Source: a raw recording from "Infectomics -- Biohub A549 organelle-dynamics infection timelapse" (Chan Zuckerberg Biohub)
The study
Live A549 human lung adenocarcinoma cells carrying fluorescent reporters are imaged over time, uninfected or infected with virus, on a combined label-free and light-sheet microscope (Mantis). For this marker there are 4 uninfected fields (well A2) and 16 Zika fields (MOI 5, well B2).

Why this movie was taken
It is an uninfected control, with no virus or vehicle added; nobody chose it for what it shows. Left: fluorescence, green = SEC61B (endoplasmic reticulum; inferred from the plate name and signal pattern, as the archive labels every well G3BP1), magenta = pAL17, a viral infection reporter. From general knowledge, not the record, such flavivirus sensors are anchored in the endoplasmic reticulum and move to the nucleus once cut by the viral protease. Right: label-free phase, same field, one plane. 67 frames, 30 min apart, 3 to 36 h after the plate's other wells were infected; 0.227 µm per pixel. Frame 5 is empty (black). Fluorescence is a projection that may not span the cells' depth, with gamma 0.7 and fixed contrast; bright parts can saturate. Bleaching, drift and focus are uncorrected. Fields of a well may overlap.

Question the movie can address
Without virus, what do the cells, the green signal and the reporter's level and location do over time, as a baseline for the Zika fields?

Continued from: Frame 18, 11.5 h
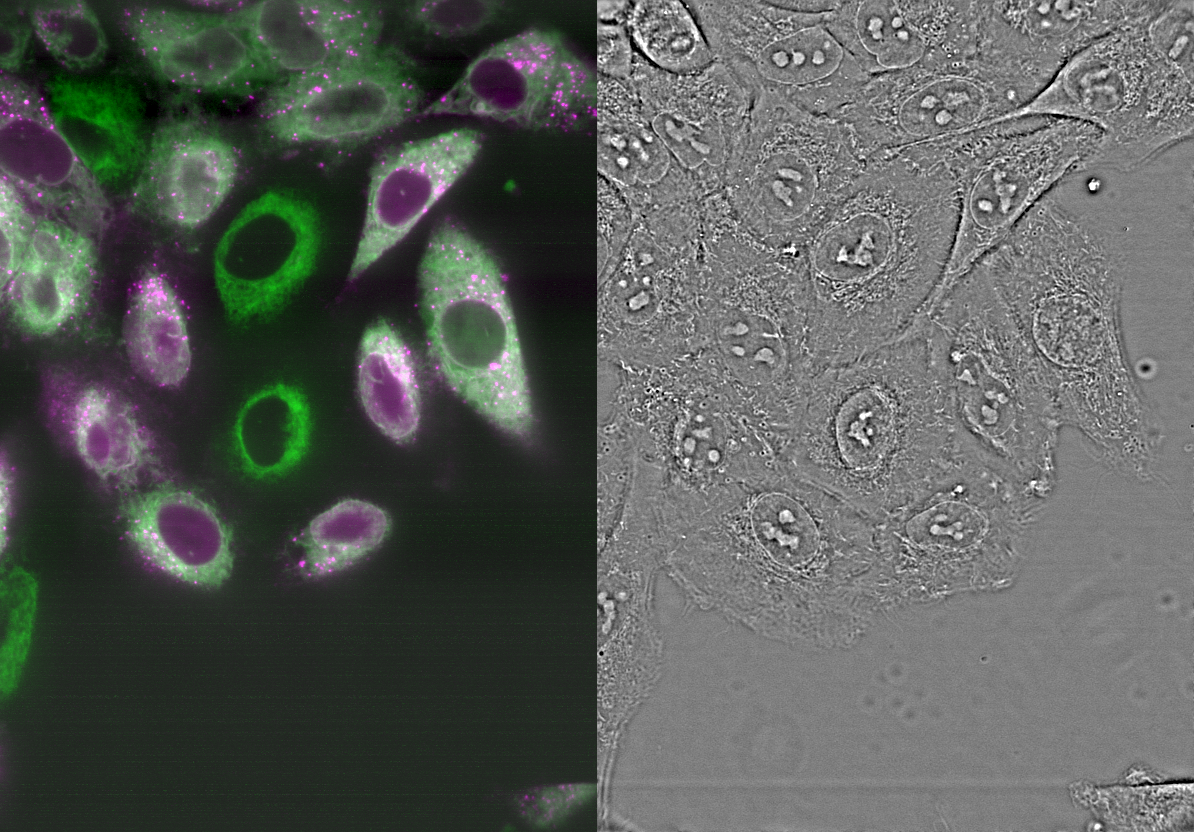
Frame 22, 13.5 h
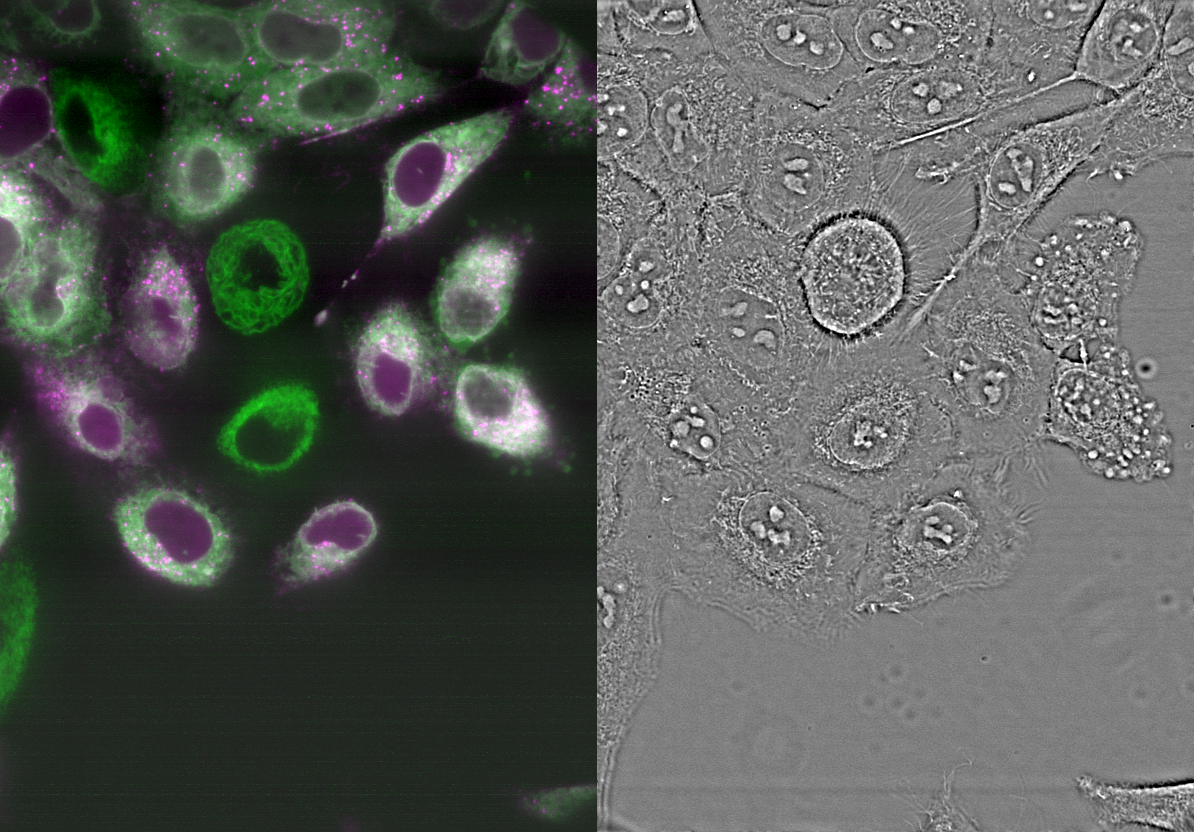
The right-hand cell divides, confirming my prophase guess, and a second cell then enters mitosis. The first rounds up by 12.0 h on pAL17-bearing retraction fibres and has become two contracted daughters by 12.5 h. By 13.0 h SEC61B surrounds their nuclei and they are re-spreading, though many round, refractile bodies, probably blebs or vesicles, persist on and around them at 13.5 h. A thin link between them is probably a midbody.

Their nuclei stay greyish like the mother's, without the strong pAL17 accumulation of the edge cell's daughters. Envelope breakdown alone therefore does not create a bright nuclear pool; daughters seem to inherit the mother's pattern, as expected if most of her reporter stays ER-anchored.

In the upper SEC61B-dominant cell, the nucleus swells and indents as nucleoli fade at 13.0 h. By 13.5 h the cell is round, with curved ER sheets or tubules around a ragged, ER-poor centre, probably chromosomes in prometaphase. Its pAL17 remains undetectable. This uninfected population is proliferating, and mitosis reshapes its ER dramatically.

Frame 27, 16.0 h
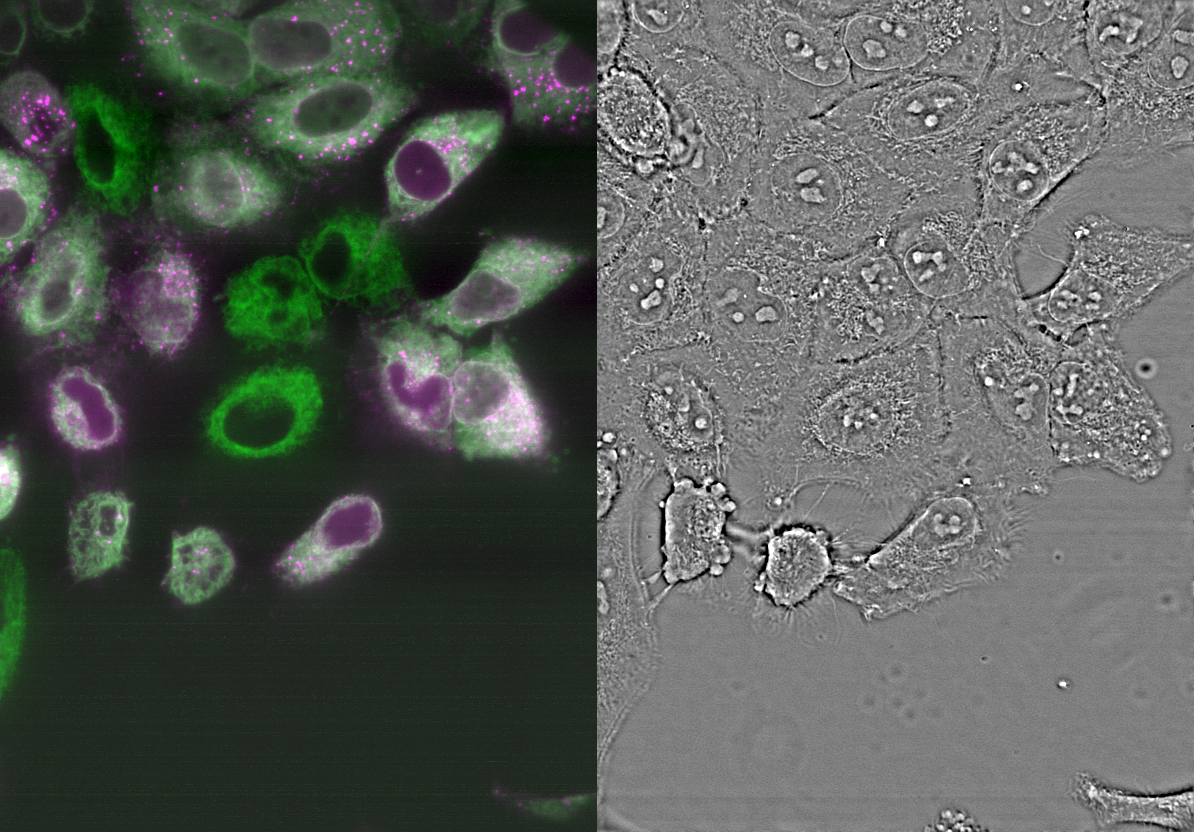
Division continues in this uninfected sheet, and a dividing cell again empties its nuclear pAL17. The undivided cell beside the lower edge daughter loses its nuclear pool by 15.0 h while still fairly spread, so envelope breakdown precedes full rounding. By 15.5 h it is round on retraction fibres, with ER around a dark, probably chromosomal centre. By 16.0 h it has become two blebbing daughters joined by a thin bridge. Neither yet has a bright pAL17 nucleus; import will probably follow as envelopes re-form.

The SEC61B-dominant cell elongates and blebs at 14.0 h and has two re-spreading daughters by 14.5 h. SEC61B rims their nuclei, one partitioned at 15.0 h, and both nuclei stay dark, supporting inheritance of the mother's reporter pattern. A cell at the upper-left border loses its pAL17-filled nucleus by 15.5 h and looks rounded with blebs by 16.0 h, probably another mitosis.

The right-hand daughters lose most of their refractile bodies as they flatten, which favours transient blebs over death. The upper edge daughter's nucleus indents deeply yet retains pAL17.

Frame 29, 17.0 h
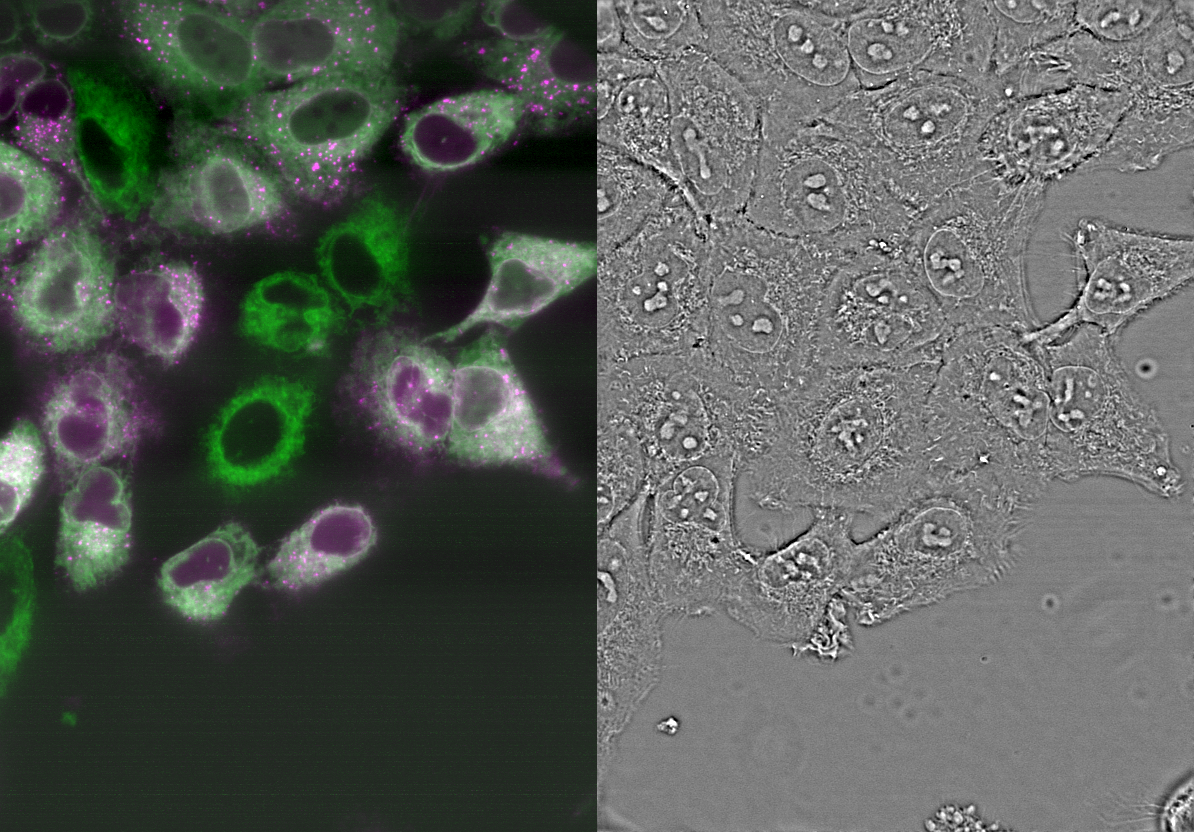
The daughters that lacked bright pAL17 nuclei at 16.0 h have refilled them within half an hour, as predicted. At 16.5 h SEC61B encloses a crescent-shaped and an oval nucleus, both already holding pAL17 at roughly half the level of their cytoplasm, while blebs subside and lamellae spread. By 17.0 h both cells are nearly flat with distinct nucleoli, although the left nucleus is notched by an ER-lined fold. This second example strengthens the case for reimport of soluble reporter after division, rather than new cleavage.

The upper-left cell was probably dividing too: it flattens by 16.5 h and shows two adjacent pAL17-filled nuclei, or lobes of one, by 17.0 h.

An SEC61B-positive fragment lies between the new daughters at 16.5 h, and a small refractile SEC61B body sits on open substrate at 17.0 h. Neither carries the pAL17 that fills these daughters, so they are more likely drifting remains of an SEC61B-dominant cell than pieces shed in this division.

Around the right-hand gap, one cell draws in its lamella and another pulls away on an ER-containing tail. SEC61B-dominant nuclei stay dark.

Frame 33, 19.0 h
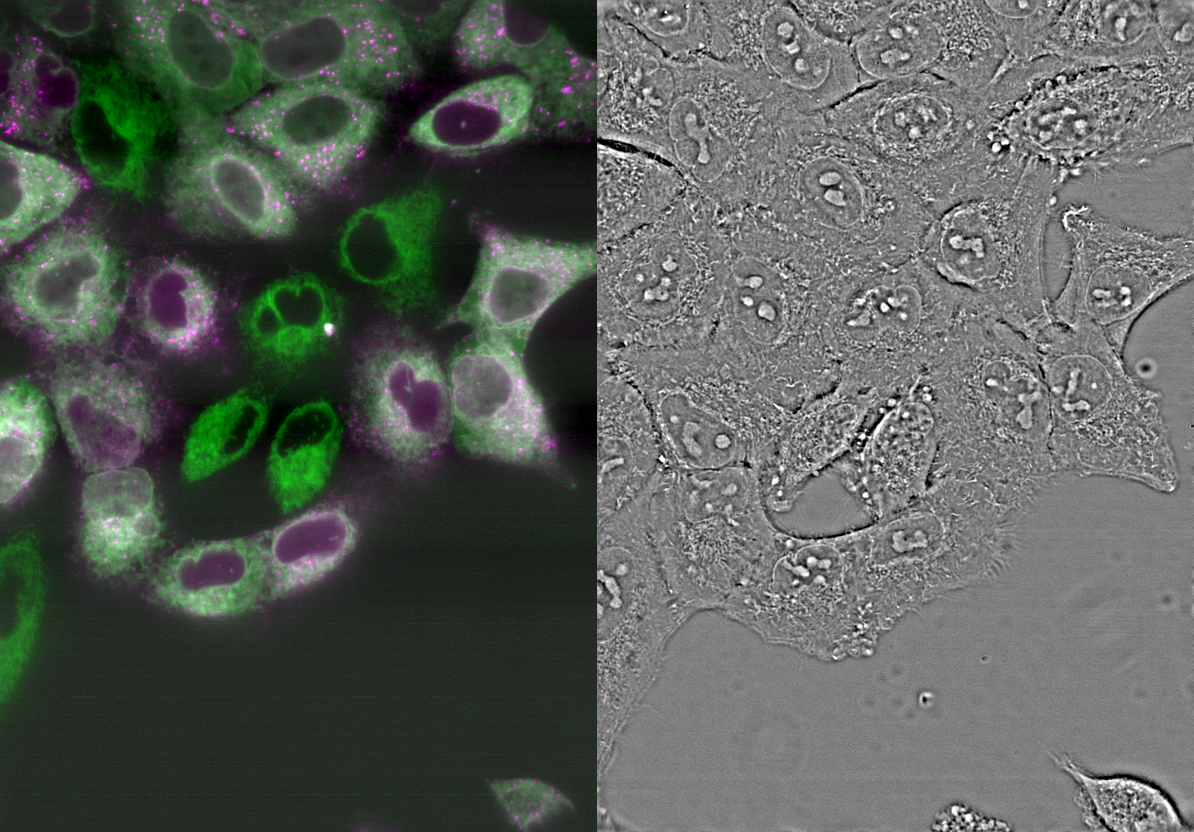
A second SEC61B-dominant cell divides, and its ER reorganises at every step. At 17.5 h its nucleoli are gone, the nuclear rim is deeply indented and branched ER reaches into the interior, which fits early envelope breakdown. By 18.0 h the cell has contracted, opening bare substrate beside it, and layered ER surrounds an elongated ER-poor centre, probably chromosomes. Two blebbing daughters, still joined, follow at 18.5 h. By 19.0 h SEC61B rims both nuclei and the cells are re-spreading. Both nuclei stay dark, again matching the mother's pattern.

The left of the two newest edge daughters and the cell above it look paler and mottled over their nuclei, without rounding. In that daughter SEC61B signal over the nucleus more than doubles from 17.0 h while pAL17 does not fall, so ER now lying over the nucleus, or focus, explains the change rather than reporter export.

A compact body bright in both channels settles beside the partitioned SEC61B-dominant nucleus, perhaps debris. The other newest edge daughter and its older neighbour smooth a crumpled margin into a shared front, the tailed cell spreads back against its neighbours, and a pAL17-bearing cell crawls in across open substrate.

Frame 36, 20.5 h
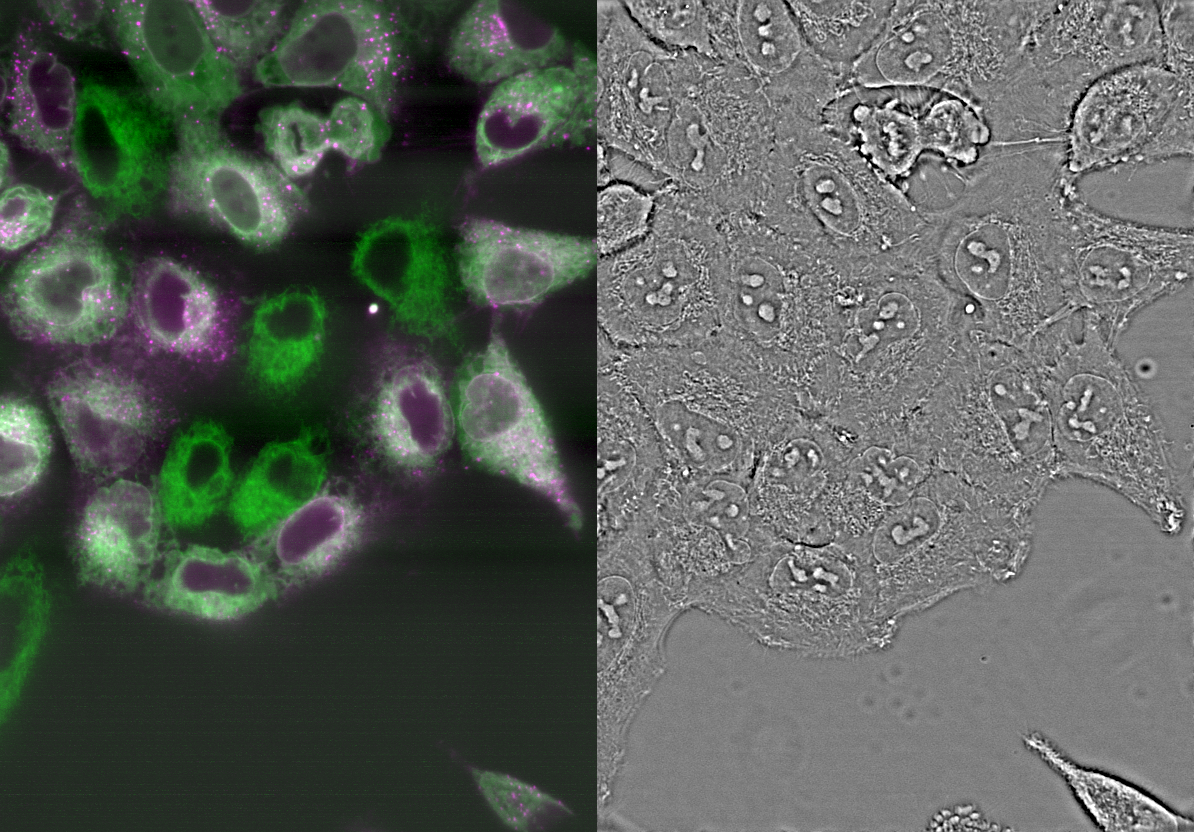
Another pAL17-bearing cell divides near the top, passing from loss of nucleoli at 19.5 h to furrowing daughters by 20.5 h. At 20.0 h it has pulled away from its neighbours and its nuclear outline is jagged, probably prometaphase, while its pAL17 puncta look larger and peripheral, perhaps clustered or simply stacked in a thicker cell. By 20.5 h a narrow waist joins the daughters, and an ER-free bar in one is probably chromosomes seen edge-on. Because the mother's nucleus held little pAL17, her daughters test the inheritance pattern.

A cell at the left border rounds up at 19.5-20.0 h, with layered ER and retraction fibres. By 20.5 h a smaller body with a small SEC61B-rimmed nucleus takes its place and a second ER-rich body lies beside it, so this cell has probably divided too.

The newest SEC61B-dominant daughters flatten, regain nucleoli and close the substrate gap below them. The older partitioned nucleus loses its internal fold, so its compartments were probably lobes rather than separate nuclei. These nuclei stay dark. The bright compact body moves away from that nucleus, supporting debris. On the right, two cells draw apart, one tapering into a pAL17-rich tip.

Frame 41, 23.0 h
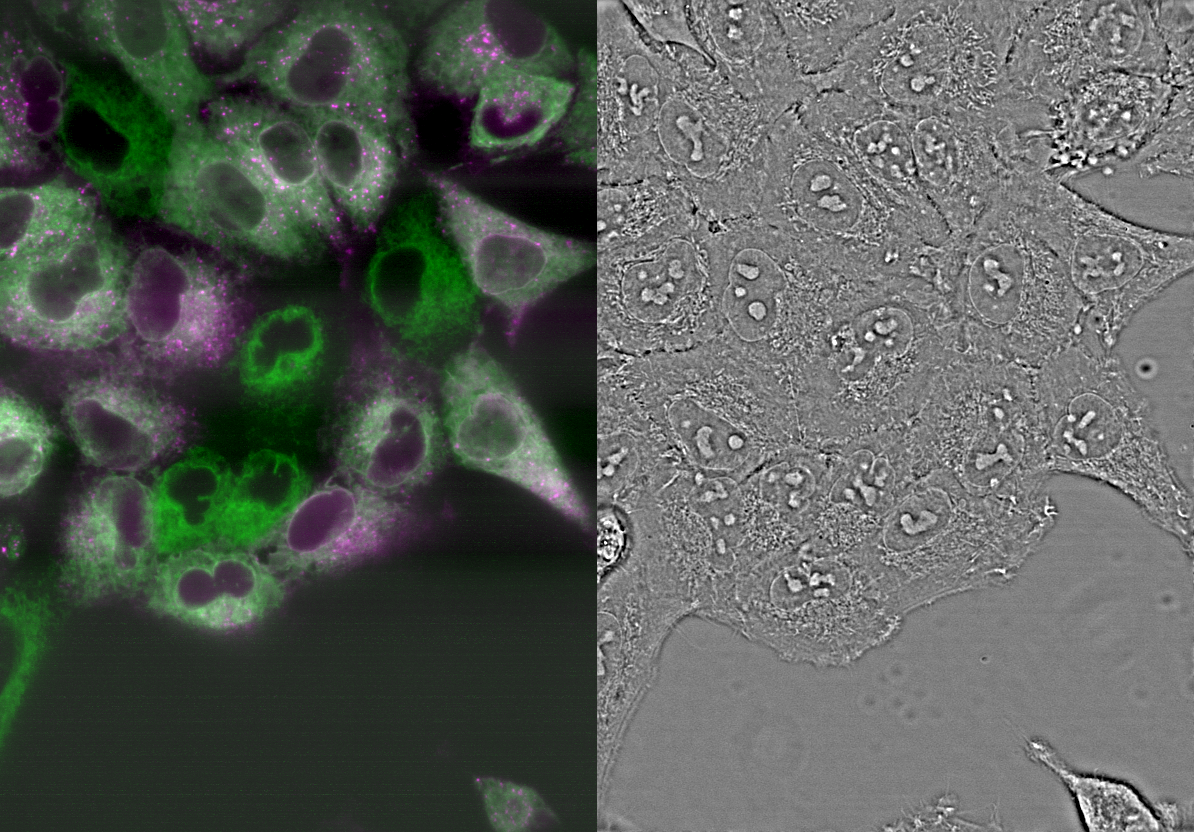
The top cell's division ends without a bright nuclear pool of pAL17, another case of daughters keeping the mother's reporter pattern. The daughters have separated by 21.0 h, and by 23.0 h they lie flat side by side, with SEC61B-rimmed, greyish nuclei, distinct nucleoli and cytoplasmic pAL17 puncta. Their nuclear pAL17 is no more than overlying ER would give.

Nuclei are now folding without division. In the right-hand daughter of the 16.0 h edge division, an ER-lined cleft splits the nucleus from 21.0 h, with pAL17 in both lobes and a single outline in phase. The young SEC61B-dominant daughters develop deep infoldings, and the older partitioned nucleus indents again; all keep nucleoli, which argues against prophase. Cytoskeletal forces on pliable envelopes are a possible cause.

The left-border cell flattens with a pAL17-filled nucleus and a similar cell spreading beside it, which supports the division inferred there. The mottled nucleus of the left newest edge daughter is clear again from 21.0 h, as SEC61B signal over it falls more than twofold and pAL17 stays, supporting overlying ER or focus over export. A small, granular refractile body with both markers appears at the left border by 21.5 h, possibly a dying cell or debris.

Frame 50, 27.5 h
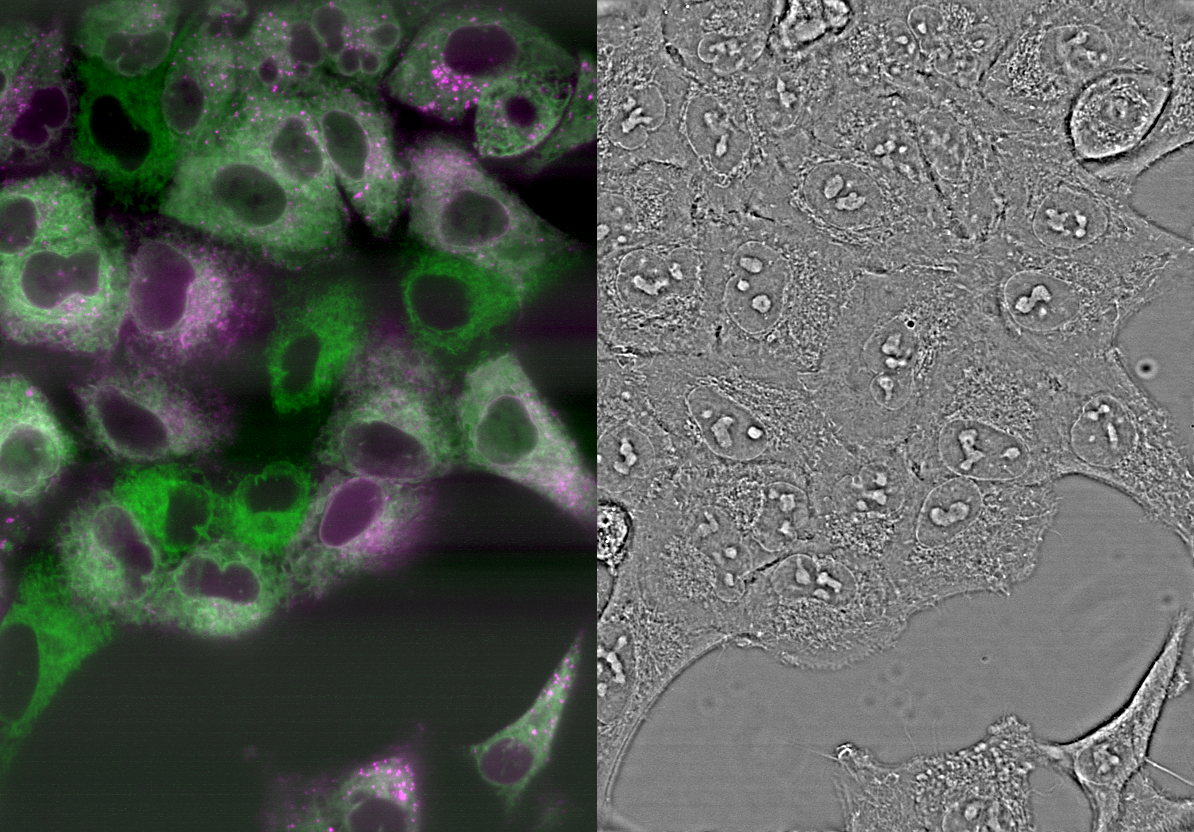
Two more cells divide at the top of the sheet. The first, with a greyish nucleus, is rounding at 24.5 h, becomes two joined daughters by 25.5 h, blebs at 26.0 h and lies flat by 27.5 h, its daughters' nuclei still greyish. Its pAL17-bearing neighbour contracts by 25.0 h, is round at 25.5-26.0 h and forms two blebbing daughters by 26.5 h. From 27.0 h SEC61B encloses several separate-looking nuclear bodies in these daughters, in phase with their own nucleoli by 27.5 h. These could be lobes still joining, as in the first edge division, or micronuclei from missegregation; whether they merge will help decide.

In the right-hand daughter of the 16.0 h edge division, the nuclear cleft has opened by 24.5 h into a single nucleus, notched again at 27.5 h, so its halves were connected. The compact upper-right cell stays contracted, but keeps an intact pAL17-filled nucleus, arguing against late mitosis or lysis.

On the right, the SEC61B-dominant cell spreads toward the free edge between its neighbours, while pAL17-bearing cells crawl in from below. SEC61B-dominant nuclei remain dark, and no clear interphase shift of pAL17 into a nucleus appears.

